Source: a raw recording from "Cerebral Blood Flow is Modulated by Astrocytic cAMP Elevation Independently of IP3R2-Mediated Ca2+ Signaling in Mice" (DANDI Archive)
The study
Astrocytes wrap the brain's blood vessels. The authors ask whether raising astrocyte cAMP changes vessel diameter, and whether this needs calcium release through the IP3 receptor type 2 (IP3R2). bPAC, a bacterial enzyme that makes cAMP under blue light, is expressed in mouse cortical astrocytes by AAV. Wild-type mice, IP3R2 knockouts, startle and whisker stimulation are compared.

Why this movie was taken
It is one of several light-pulse recordings in knockouts; this is an awake female, 14 weeks old. Somatosensory cortex is seen from above with a one-photon macroscope. Left: fluorescence of a red astrocyte calcium indicator (brighter when calcium rises); vessels are dark and single cells are not resolved. Right: smoothed brightness change from the first 14 s (grey none, white brighter, black dimmer; ±20%). Blue light is on from 14.2 to 15.2 s; the even flash then is light leaking into the camera. The clip is an excerpt, 0 to 89.4 s, 150 frames about 0.6 s apart, each averaging 3 raw frames. Motion and bleaching are not corrected; blood volume, movement and bleaching also change brightness. Scale not recorded. It was not chosen for its content and may be uneventful.

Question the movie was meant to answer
Without IP3R2, does fluorescence over the cortex or its vessels change after the blue-light pulse, and if so when, where and in which direction?

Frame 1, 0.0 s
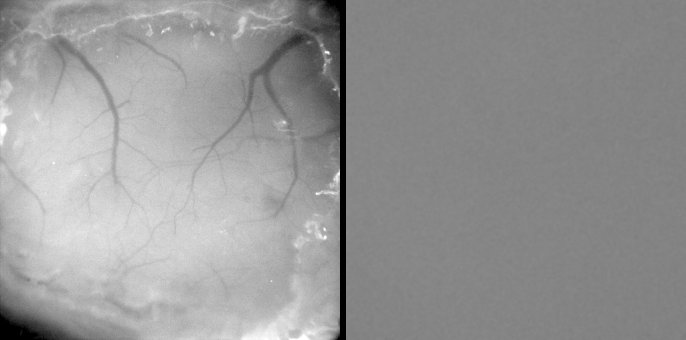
Astrocytes of the mouse somatosensory cortex are at rest here, before the blue pulse, and their pooled calcium-indicator fluorescence forms the diffuse glow between the vessels. Pial vessels cross this glow as dark, tapering trees because haemoglobin absorbs light and blood carries no indicator. The two broad trunks entering from one margin are probably veins, though one image cannot show flow direction. Beneath the surface, astrocyte endfeet wrap penetrating vessels and capillaries, where they can release vasoactive signals and buffer potassium; vessel diameter itself is set by smooth muscle and pericytes.

In astrocytes generally, Gq-coupled receptors make IP3, which opens IP3R2 on the endoplasmic reticulum and produces most large somatic calcium rises. This knockout lacks that route, but calcium entry across the membrane, mitochondria and other release channels remain. bPAC will raise cAMP directly, bypassing receptors, so the test is whether cAMP can still alter calcium or vessels. Dilation would add absorbing blood and dim the signal, so a brightness change alone will not identify calcium.

The change map is almost uniformly grey, so the cortex sits close to its own pre-pulse average, with no regional calcium or blood-volume event evident. That says nothing about absolute calcium level.

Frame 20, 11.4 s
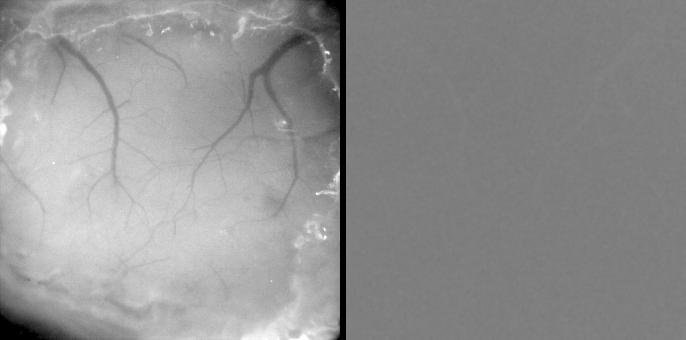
The cortex stays at rest up to about 3 s before the blue pulse. The astrocytes show no regional calcium-indicator rise, and the parenchyma remains nearly flat on the change map. In wild-type mice, arousal can release noradrenaline and drive broad astrocyte calcium rises through Gq and IP3R2. Their absence here fits the knockout, but would equally fit a mouse that was simply calm.

The two large pial trunks appear very slightly brighter than their baseline at 11.4 s, and were faintly darker at 1.8 s, by a few tenths of a percent relative to the tissue. Less absorption by haemoglobin would brighten a vessel this way, so small swings in blood content or oxygenation are possible. The trunks do not narrow and the brain does not shift. I would treat this as baseline variability: later vessel-shaped signals must clearly exceed it, and persist, before cAMP gets the credit.

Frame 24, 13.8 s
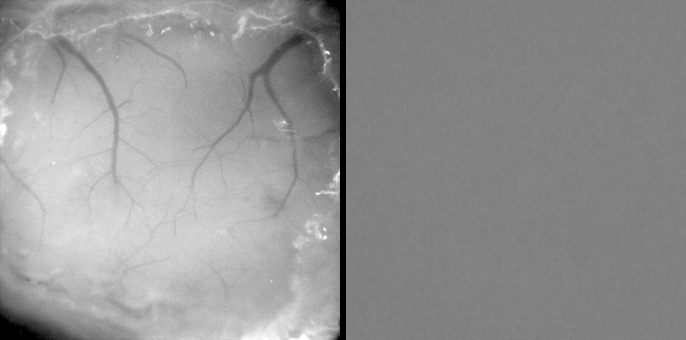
The cortex reaches the pulse at its resting level: at 13.8 s, the last moment before blue light, the astrocytes show no regional calcium-indicator change, and the parenchyma is flat on the change map. The faint brightening along the two large pial trunks was still present at 12.0 s but had faded by 12.6 s and is not visible now. It therefore came and went within a few seconds, without any stimulus, and no change in trunk width can be seen.

That supports treating it as baseline variability. Spontaneous swings in venous blood content, oxygenation or vessel tone can run on this timescale in awake mice; at 12.0 s the thick trunks lost slightly more contrast than the fine branches, which is not what defocus would do. bPAC should be nearly inactive now, although it has some dark activity and can raise resting cAMP in some cells (PMC8522238), so the astrocytes' starting cAMP is unknown. A light-evoked vascular response would need to outlast or exceed this few-second fluctuation.

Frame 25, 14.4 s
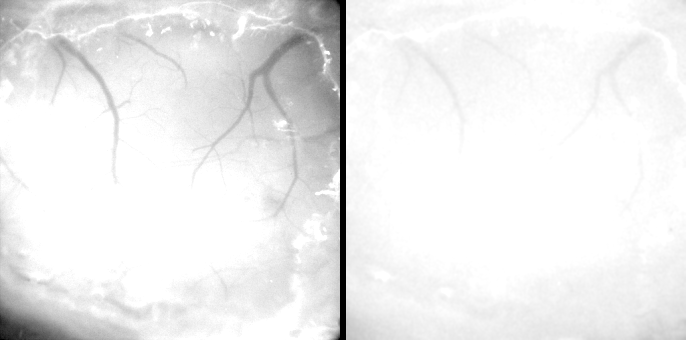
The astrocytes are now under the blue pulse, so bPAC's flavin-binding light sensor should be switching on its cyclase and starting to turn ATP into cAMP. The frames cannot show this. The cortex brightens everywhere within one frame, most strongly in its central and lower part, where it exceeds the range shown; that is leaking blue light, and its pattern probably follows the illumination, so it cannot be read as a calcium rise.

The large pial trunks gain less brightness than the tissue around them, as expected where haemoglobin absorbs light, and where still visible they show no obvious widening. Fine branches vanish only because the tissue there is off the displayed scale.

In other work, cAMP-gated currents driven by bPAC in neurons peak about a second after light onset and halve only over about 10 s (PMC8522238), so cAMP, and any effect through PKA or Epac, may build after the flash. Some red calcium indicators brighten under blue light without calcium, and an awake mouse may notice the flash; either could contribute to what follows.

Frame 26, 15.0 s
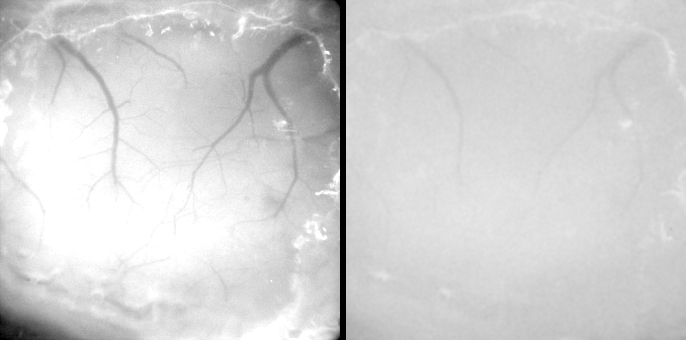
The astrocytes are at the end of their blue-light exposure, and cAMP is probably now accumulating in them, since bPAC has had most of a second to work and its active state outlasts the light. Neither step is visible here. The cortex's extra brightness falls sharply everywhere between 14.4 and 15.0 s but remains above baseline. It keeps the flash's pattern, with a broad rise across tissue and less gain over the large pial trunks. The likeliest reason is that this averaged frame straddles the end of the pulse, so the remainder is mostly leaked light; a small calcium rise or light effect on the indicator could be hidden within it.

The fine pial branches reappear as saturation recedes, so this is not new blood filling. The trunks keep their course and show no clear change in width. Smooth muscle typically takes a second or more to change vessel diameter, so the lack of dilation does not yet argue against a cAMP effect.

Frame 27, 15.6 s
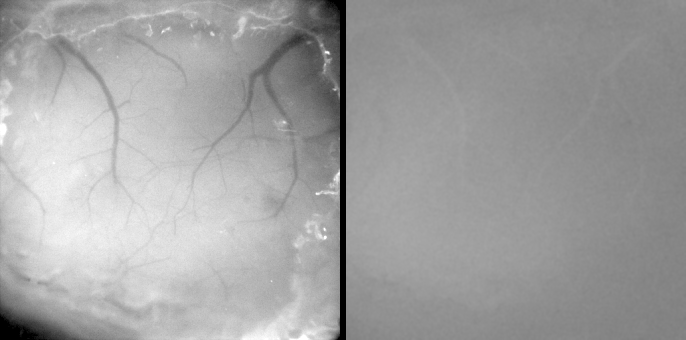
The astrocytes are now out of the blue light, and most of the cortex's extra brightness vanishes between 15.0 and 15.6 s. This supports the earlier reading that the signal at 15.0 s was mainly leaked light. cAMP is probably still accumulating, since bPAC's active state outlasts the pulse.

A brightening of a few percent remains across the parenchyma, about 5% in the left half of the window and 2% in the right. The leak at 15.0 s was nearly even from left to right and strongest centrally, so the remainder does not simply copy the flash. An early calcium rise entering by routes other than IP3R2 is possible, and so is blue light acting directly on the red indicator. Time course may help: in R-GECO1 the light-induced state fades with a half-life under a second (PMC3586699), whereas a cAMP-driven signal could build. The indicator here may differ.

The large pial trunks have switched from gaining less than the tissue to gaining slightly more, without visibly narrowing. Reduced blood content would do this, but the contrast resembles the spontaneous fluctuation at 11.4 s, so it does not yet show constriction.

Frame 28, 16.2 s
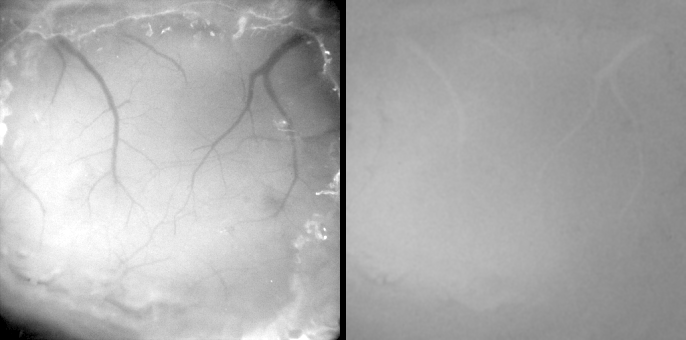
The astrocytes may be raising their calcium now, about a second after the blue light ended. The cortex brightens again between 15.6 and 16.2 s, to about 7% above baseline in typical parenchyma and nearly 10% in the lower-left part. Leaked light cannot explain growth in darkness, and a fading light effect on the indicator becomes unlikely as the sole cause. The timing suits cAMP acting on calcium entry through the membrane or other non-IP3R2 routes, though the frames show neither cAMP nor the route. A startle response to the flash, or loss of blood from small vessels, could also brighten the tissue.

The large pial trunks and several branches now stand out more clearly above the surrounding tissue, more extensively than at 11.4 s. Less absorption by blood could cause this, with constriction one possibility, but no trunk visibly narrows. The window margin hardly brightens, which gives it a faint relief, but the brain has not moved detectably. Persistence will be informative.

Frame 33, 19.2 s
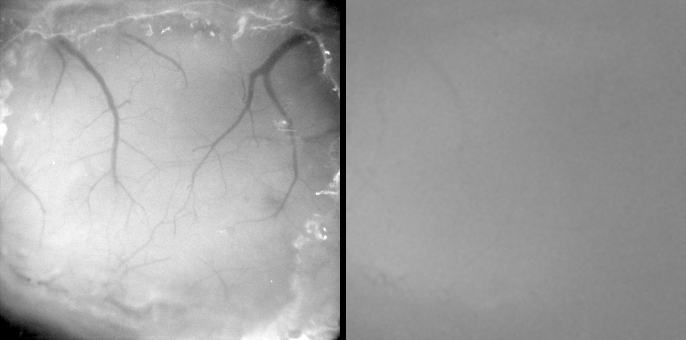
The cortical signal is falling back after a brief rise. Parenchymal brightness peaks around 16.8 s, at about 7% above baseline and 10% in the lower left, stays raised to about 18.0 s, and by 19.2 s has lost about half of its gain, with some 6% still present in the lower-left tissue. If this was astrocyte calcium, pumps and exchangers probably cleared it within seconds. A startle-linked change in blood content remains possible, and cAMP probably outlasts such a short signal, so the signal does not simply track it.

The pial trunks follow a different course. The left trunk loses its extra brightness by 16.8 s and from 17.4 to 19.2 s rises slightly less than the tissue beside it; the right trunk keeps its extra brightness until about 18 s and then matches the tissue. Blood refilling the left trunk would do this, but so would any fixed background light, because a dark vessel then shares less of a large tissue rise. The trunk's contrast in the fluorescence itself is only about 5% deeper than baseline, as it was in the first seconds, and it does not widen, so dilation is not shown.

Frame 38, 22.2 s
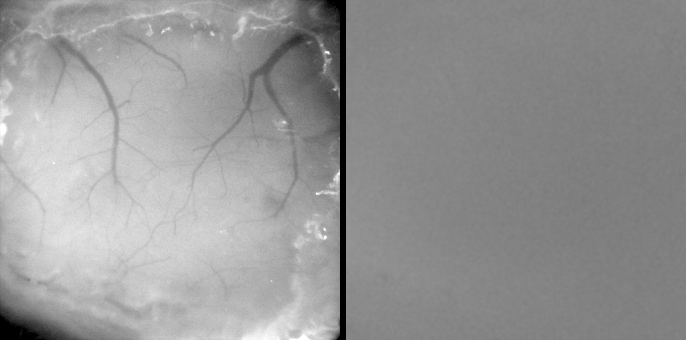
The cortex falls back to near its pre-pulse level, about seven seconds after the blue light ended, but not smoothly. Parenchymal brightness drops to about 2.6% above baseline at 19.8 s, climbs again to about 3.5% at 21.0 s, then falls quickly to about 0.5% at 22.2 s, with slightly more left in the lower-left tissue. Whatever raised the main signal, astrocyte calcium or reduced blood absorption, was transient. cAMP may well still be elevated, but nothing here reports it.

The second, smaller rise comes together with a swing in the pial vessels, which makes a shared fall in blood absorption likelier than a second calcium event. The large trunks and some branches brighten at 20.4 to 21.0 s, losing about a tenth of their contrast, fade at 21.6 s and match the tissue at 22.2 s, without narrowing. Thick trunks lose slightly more contrast than fine branches, and fixed bright spots at the margin lose least, whereas defocus would blur the fine structures first. Venous pressure, blood content or oxygenation altered by breathing or movement therefore fits better. There is still no sustained dilation or constriction.

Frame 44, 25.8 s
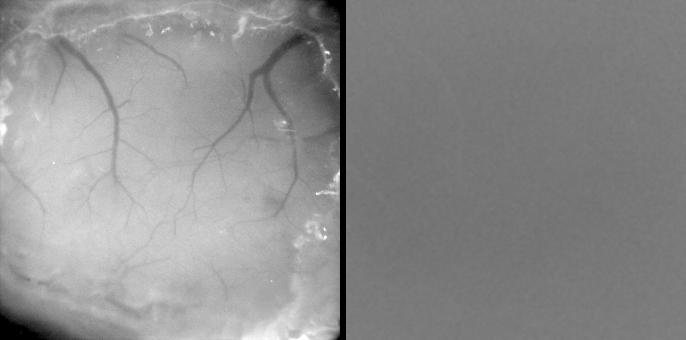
The cortex does not settle at its pre-pulse level but drifts through it: parenchymal brightness falls from 22.2 to 25.8 s, ending about one or two percent below baseline, a little more in the central and lower tissue.

Two causes fit. Astrocyte calcium may be falling slightly below rest, or more blood may be entering the tissue's capillaries and small arterioles and absorbing the fluorescence. Dilation could follow cAMP, or a startle, after such a delay, but this signal cannot separate them. Bleaching alone is less likely, because the tissue stayed nearly flat before the pulse.

The large pial trunks dim less than the tissue; the left one looks faintly brighter than its surroundings from 23.4 s and is barely visible by 25.8 s. Neither visibly changes width, so the dimming is not explained by these trunks filling. Whether it persists matters, since it is still small.

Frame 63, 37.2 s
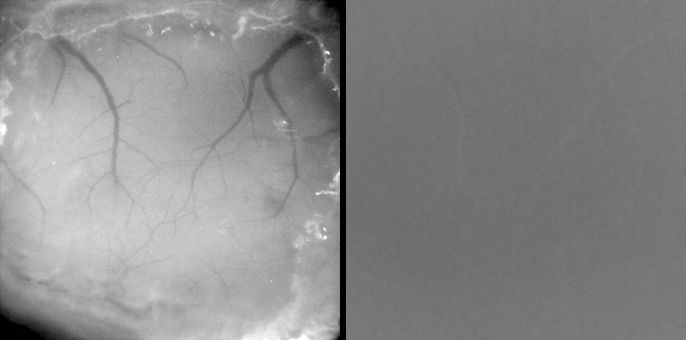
The cortex stays slightly below its pre-pulse baseline, with small fluctuations on top. The parenchyma is about 2% low at 27.6 s, holds at 1 to 2% low through the next eight seconds apart from one brief return to within about half a percent of baseline at 33.6 s, then sinks to about 2% below by 37.2 s, all of it broad and without a focus. Bleaching cannot produce the brief recovery, but it could share in the low level beneath it. More absorbing blood in small vessels, or slightly lower astrocyte calcium, could hold the signal down. The low spell therefore neither confirms nor excludes the delayed dilation suggested at 25.8 s.

The pial trunks stay faintly brighter than the tissue throughout, by about half a percent, most clearly on the left at 28.2 to 28.8 s and again at 33.0 to 33.6 s, and more weakly at 37.2 s. This outlasts the pre-pulse swing, so modestly lower blood absorption in these vessels is possible. No narrowing is visible, so constriction through cAMP remains unproven.

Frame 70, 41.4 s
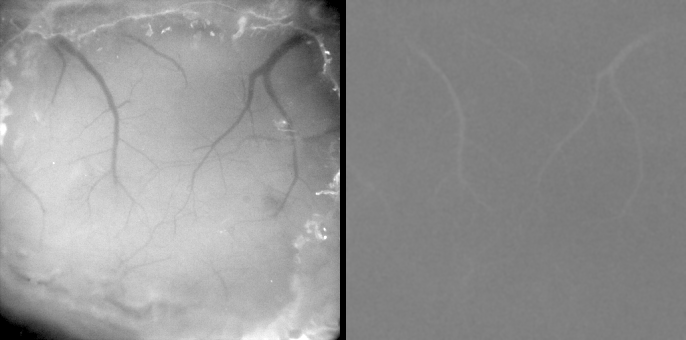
The pial vessels go through two quick swings in absorption while the parenchyma first stays about 2% below baseline. The large trunks and some branches brighten at 38.4 s, fall back at 39.6 s to a faint excess over the tissue, then brighten sharply between 40.2 and 40.8 s and stay bright at 41.4 s, when they have lost about 13% of their pre-pulse contrast.

Both trees change together within about half a second, too fast for slow cAMP-driven relaxation or constriction to be the likely cause. Blood content or oxygenation shifting with breathing or body movement fits better. No trunk narrows or moves, and the fine branches and fixed bright spots keep more of their contrast than the trunks, which argues against a focus shift.

The tissue rises by about 2.5% from 40.2 to 41.4 s, returning close to baseline, more on the left than on the right. Small vessels may be losing blood, or astrocyte calcium may be rising. Like the brightening at 16.2 s it joins tissue and vessels, but it is only about a third as large as the rise after the flash. Spontaneous swings of this kind can therefore add to that earlier rise without accounting for all of it.

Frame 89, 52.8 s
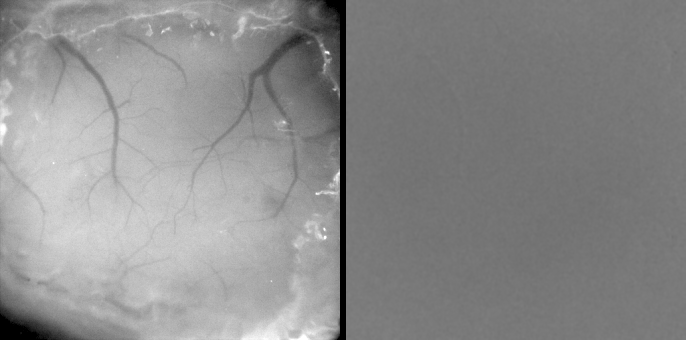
The cortex keeps fluctuating around its pre-pulse level, with no sustained response about 38 s after the light. The parenchyma dims to about 2% below baseline by 43.2 s, recovers to baseline or slightly above from 45.0 s and stays near it until 50.4 s, then falls to about 2% below by 52.2 to 52.8 s, so the low level described at 37.2 s was not a new set point.

The large pial trunks brighten again at 45.0 s and around 48.6 to 50.4 s. They match the tissue or fall slightly below it at 43.2 s and 51.6 to 52.2 s, without changing width. They partly fade at 46.8 s as the tissue dims too, so the two move largely together. Shifting blood content or oxygenation in surface veins, plus slower vasomotion or calcium changes in the tissue, could produce this. The brain also makes one real sideways step at about 48.6 s, a few percent of a trunk's width, and does not fully return; this gives the faint relief at the window margin at 49.2 and 51.0 s.

bPAC has probably switched off by now, and phosphodiesterases should be clearing the cAMP. The vessel swings are as large as those soon after the pulse, which weakens a cAMP reading for the vessels. The tissue swings are not: they span about 3%, less than half the rise after the flash.

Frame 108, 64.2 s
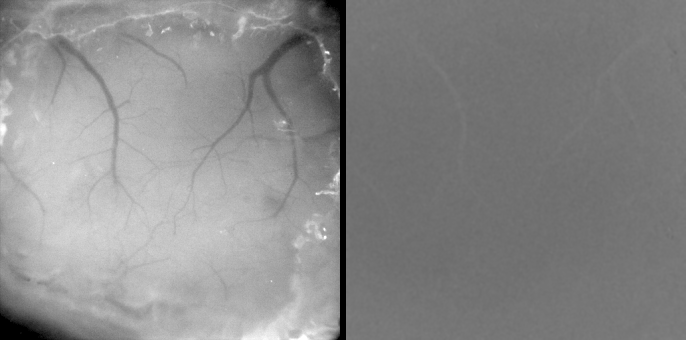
The cortex enters a quieter phase, with its parenchyma staying about 2 to 3% below the pre-pulse level from 52.8 to 64.2 s and slightly lowest near 62.4 s. The dimming is broad, a little deeper in central tissue than toward the margins, and no local astrocyte calcium event stands out. It lies about one percent deeper than the low spell around 25 to 36 s, so a slow component may underlie the fluctuations: gradual bleaching of the indicator, more blood in small vessels, or slightly lower astrocyte calcium. Earlier recoveries argued against bleaching as the only cause, not against it contributing.

The large pial trunks again sit faintly above the tissue, most clearly at 56.4 and 64.2 s, and weaken between, without visibly changing width. Small swings in blood content or oxygenation still fit best. Nearly 50 s after the light, with cAMP probably being cleared, the late drift cannot be assigned to bPAC, and no sustained constriction or dilation is visible.

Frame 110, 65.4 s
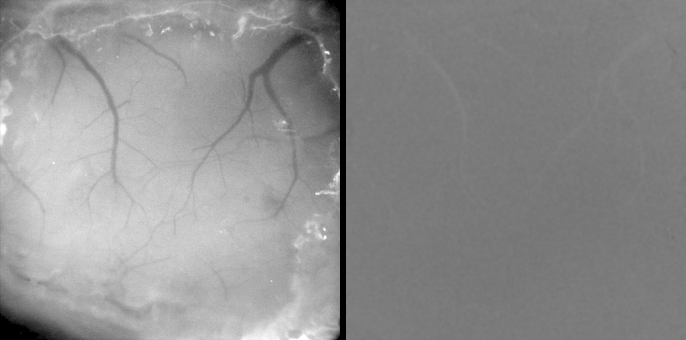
The cortex is leaving its low spell: parenchymal brightness climbs in two even steps from 64.2 to 65.4 s, regaining a percent or two across the whole window and ending about one percent below its pre-pulse level. No patch of astrocytes leads the rise. Bleaching cannot reverse, so the part regained here was not bleaching; a rise this short says little about what set the slower low level beneath it.

Blood leaving small vessels, a modest astrocyte calcium rise, or both could produce it. The large pial trunks stay faintly brighter than the tissue throughout, so they brighten with it, as they did around 41 s, and neither visibly changes width. A shared fall in absorbing blood would fit, perhaps from a small movement or change in arousal. At 50 s after the light, this looks like another ongoing fluctuation, not a bPAC response.

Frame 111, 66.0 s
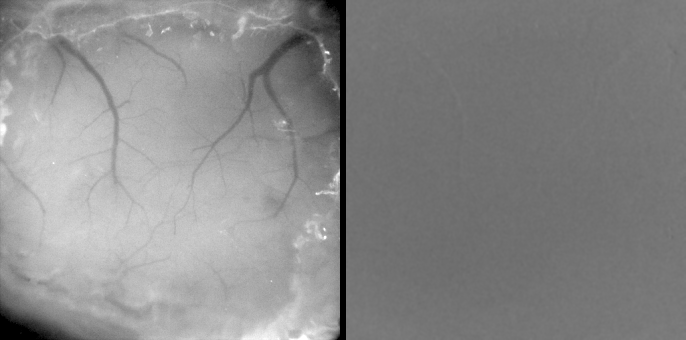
The cortex gives back its brief recovery almost at once: between 65.4 and 66.0 s the parenchyma dims by a percent or two across the whole window, returning to about 2.4% below its pre-pulse level. No patch leads or lags. The large pial trunks lose most of their extra brightness in the same step, leaving only a faint trace along the left one, and neither visibly changes width.

Tissue and surface vessels falling together within about half a second suggests a shared cause, probably blood returning as venous pressure shifts with breathing or movement, though a small illumination change could add to it. Astrocyte calcium usually declines over seconds, so its clearance is a less likely sole explanation. Because the rise did not last, a slow component, including bleaching, may persist beneath these swings. Nothing here points to a late bPAC effect.

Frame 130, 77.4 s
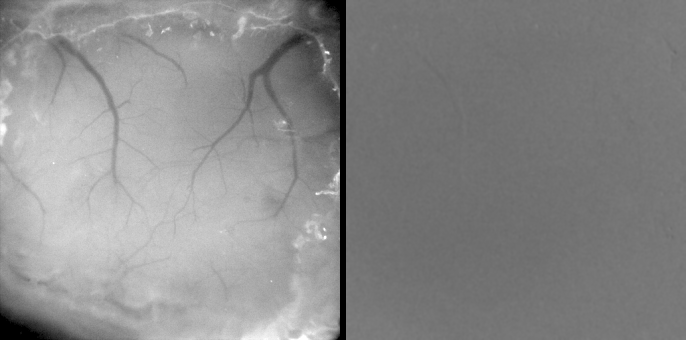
The cortex stays in its slightly low state, its parenchyma about 2% below the pre-pulse level for most of 66.0 to 77.4 s, with no local astrocyte calcium event. The pial vessels make one more swing. Their contrast on the change map nearly disappears around 69.6 to 72.0 s, returns along both large trunks at 73.8 s, and is clearest at 75.6 s, when some branches join and the tissue lifts slightly. By 77.4 s most of it is gone, leaving a thin trace along the left trunk. No trunk visibly changes width.

Both trees again rise and fall together within a few seconds, which suits a shared change in venous blood content or oxygenation, perhaps from breathing or movement. The thin residual trace runs along the vessel like an edge and fits the small sideways offset the brain has kept since about 48.6 s, not a new movement. About a minute after the pulse, the swing resembles those before and soon after it. This adds no support for a bPAC effect, although the persistently low tissue level still leaves room for bleaching or a slow physiological drift.

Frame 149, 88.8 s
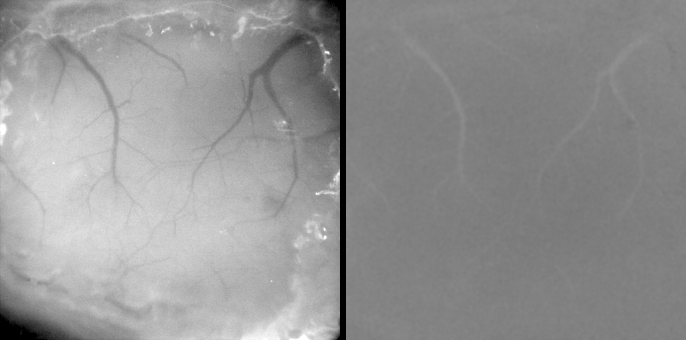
The cortex runs through two more spontaneous swings over a minute after the pulse. From 79.8 s the large pial trunks, some branches and the parenchyma brighten together; the trunks peak at about 81.0 s and the tissue, rising from 3% below baseline to about half a percent below, peaks at about 82.2 s. By 82.8 s the trunks have lost about half of their extra brightness. The tissue is low again at 85.2 to 87.0 s, with a faint excess left in the trunks, then both brighten by 88.8 s, with no local astrocyte calcium event or visible change in trunk width.

Surface veins losing blood slightly before small vessels, or before a change in astrocyte calcium, could give the trunks their lead of about a second at most. In other awake mice, running causes an early fall of haemoglobin in large draining veins ahead of the wider cortical response (PMC11931294); whether this mouse moved is not recorded.

The tissue's brief returns toward baseline keep any net loss small, though a slow loss of about one percent could lie beneath them. In this knockout, the clearest candidate response remains the brief, broad brightening about 1 to 3 s after the light, but one trial cannot separate calcium, startle and blood volume, and no sustained vessel change is shown.

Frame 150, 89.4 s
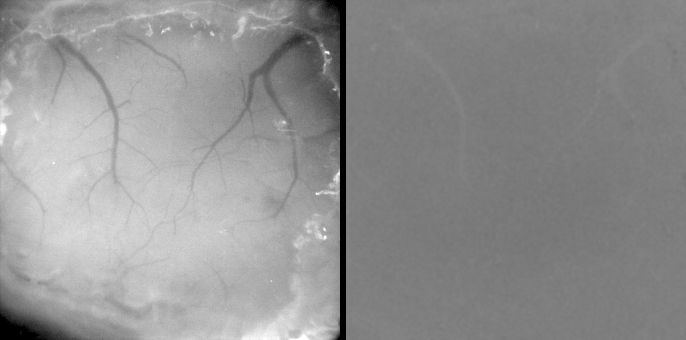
The cortex ends the recording in another quick reversal. Between 88.8 and 89.4 s the large pial trunks lose about half of their extra brightness, their branches nearly match the tissue, and the parenchyma dims very slightly everywhere, with no local astrocyte calcium event.

Trunks and fine pial branches both look darker at 89.4 s than at 88.8 s, while the trunks keep their width. Blood refilling, or becoming less oxygenated, would darken them in this way. A return to focus fits less well: it would sharpen the finest branches and the fixed bright spots at the margin most, yet the trunks regain the most contrast and the fixed spots hardly change. Both trees changing within half a second points to a shared pressure or movement-linked change in their blood, though its trigger is not visible.

A late bPAC effect gains no support. The brief brightening after the light remains the main candidate response, but its vessel component may be one of these haemodynamic swings, and repeated trials with a haemoglobin reference would be needed to isolate calcium.

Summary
In this cortex, astrocytes carry the calcium indicator, while haemoglobin in the vessels absorbs its light, so brightness mixes calcium with blood volume and oxygenation. Blue light should make bPAC produce cAMP; without IP3R2, any calcium rise must use other routes. Neither cAMP nor the route is visible.

From 0 to 13.8 s the parenchyma stayed within about 1% of baseline, while the large pial trunks swung faintly around 11.4 s. Leaked light dominated at 14.4 and 15.0 s. A brightening of about 4% remained at 15.6 s, grew at 16.2 s, peaked near 16.8 s at about 7% (10% in the lower left), lasted to about 18 s and was half gone by 19.2 s. After a smaller second rise at 20.4 to 21.0 s, shared with the pial vessels, it was nearly gone by 22.2 s. The tissue then stayed 1 to 2% low from about 25 to 40 s, returned to baseline at 41.4 s and 45 to 50 s, and was 2 to 3% low from about 52 s, with brief returns such as 65.4, 82.2 and 88.8 s. The trunks repeatedly brightened and faded (for example at 20.4, 41.4, 75.6 and 88.8 s) without visible change in width.

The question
The movie answers this partly. Fluorescence did change after the pulse: it rose broadly, most in the lower-left parenchyma, from 15.6 to about 18 s, then fell to 1 to 2% below baseline by 25.8 s. Growth between 15.6 and 16.8 s, after the light ended, rules out leakage as the sole cause. The 7% peak is more than twice the largest later spontaneous swing (about 3%). A smaller rise followed the pulse in another recording of this mouse (about 4%, peak near 18 s), in two other knockouts (2 to 3%) and in one wild-type (nearly 5%), so it is repeatable and does not appear to need IP3R2, though these few recordings cannot compare its size between genotypes.

The trunks brightened too at 15.6 and 16.2 s, but similar swings occurred at 11.4 s and through to 89.4 s, so their change is not specific to light. Their contrast averaged about 5% below its pre-pulse value after 24 s, but it returned to that value several times and the pre-pulse period is short, so no sustained dilation or constriction is shown. No recording without bPAC was available, and calcium, startle, blood and a light effect on the indicator cannot be separated here.

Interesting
1. The early tissue brightening was more than twice as strong on the left as on the right, while the leaked light was nearly even. Spontaneous swings at 41 and 45 s also leaned left, though less (about 1.6-fold), so part of the pattern probably reflects where indicator light dominates. The rest could be uneven bPAC expression, cAMP signalling or a light effect on the indicator. Confidence is moderate for the pattern, low for the cause. Graded light doses, in mice with and without bPAC, would separate these.

2. Both pial trees brightened and faded together, often within about half a second, before and long after the pulse, losing up to about 15% of their contrast. Thick trunks lost at least as much contrast as fine branches, and fixed spots lost least, which argues against focus and favours a change in the blood's absorption. Running lowers haemoglobin early in large draining veins of awake mice (PMC11931294). Recording breathing, body movement and haemoglobin would test it.

3. Tissue and trunks swung largely together after 24 s, with the trunks leading by about 0.6 s at most, while in the flash response the tissue stayed bright to 18 s after the left trunk had lost its excess by about 17 s. That separation suggests the flash response contains something beyond the ordinary vessel swings. Confidence is low, from one trial. Cross-correlation over many trials, with haemoglobin imaging, would test it.

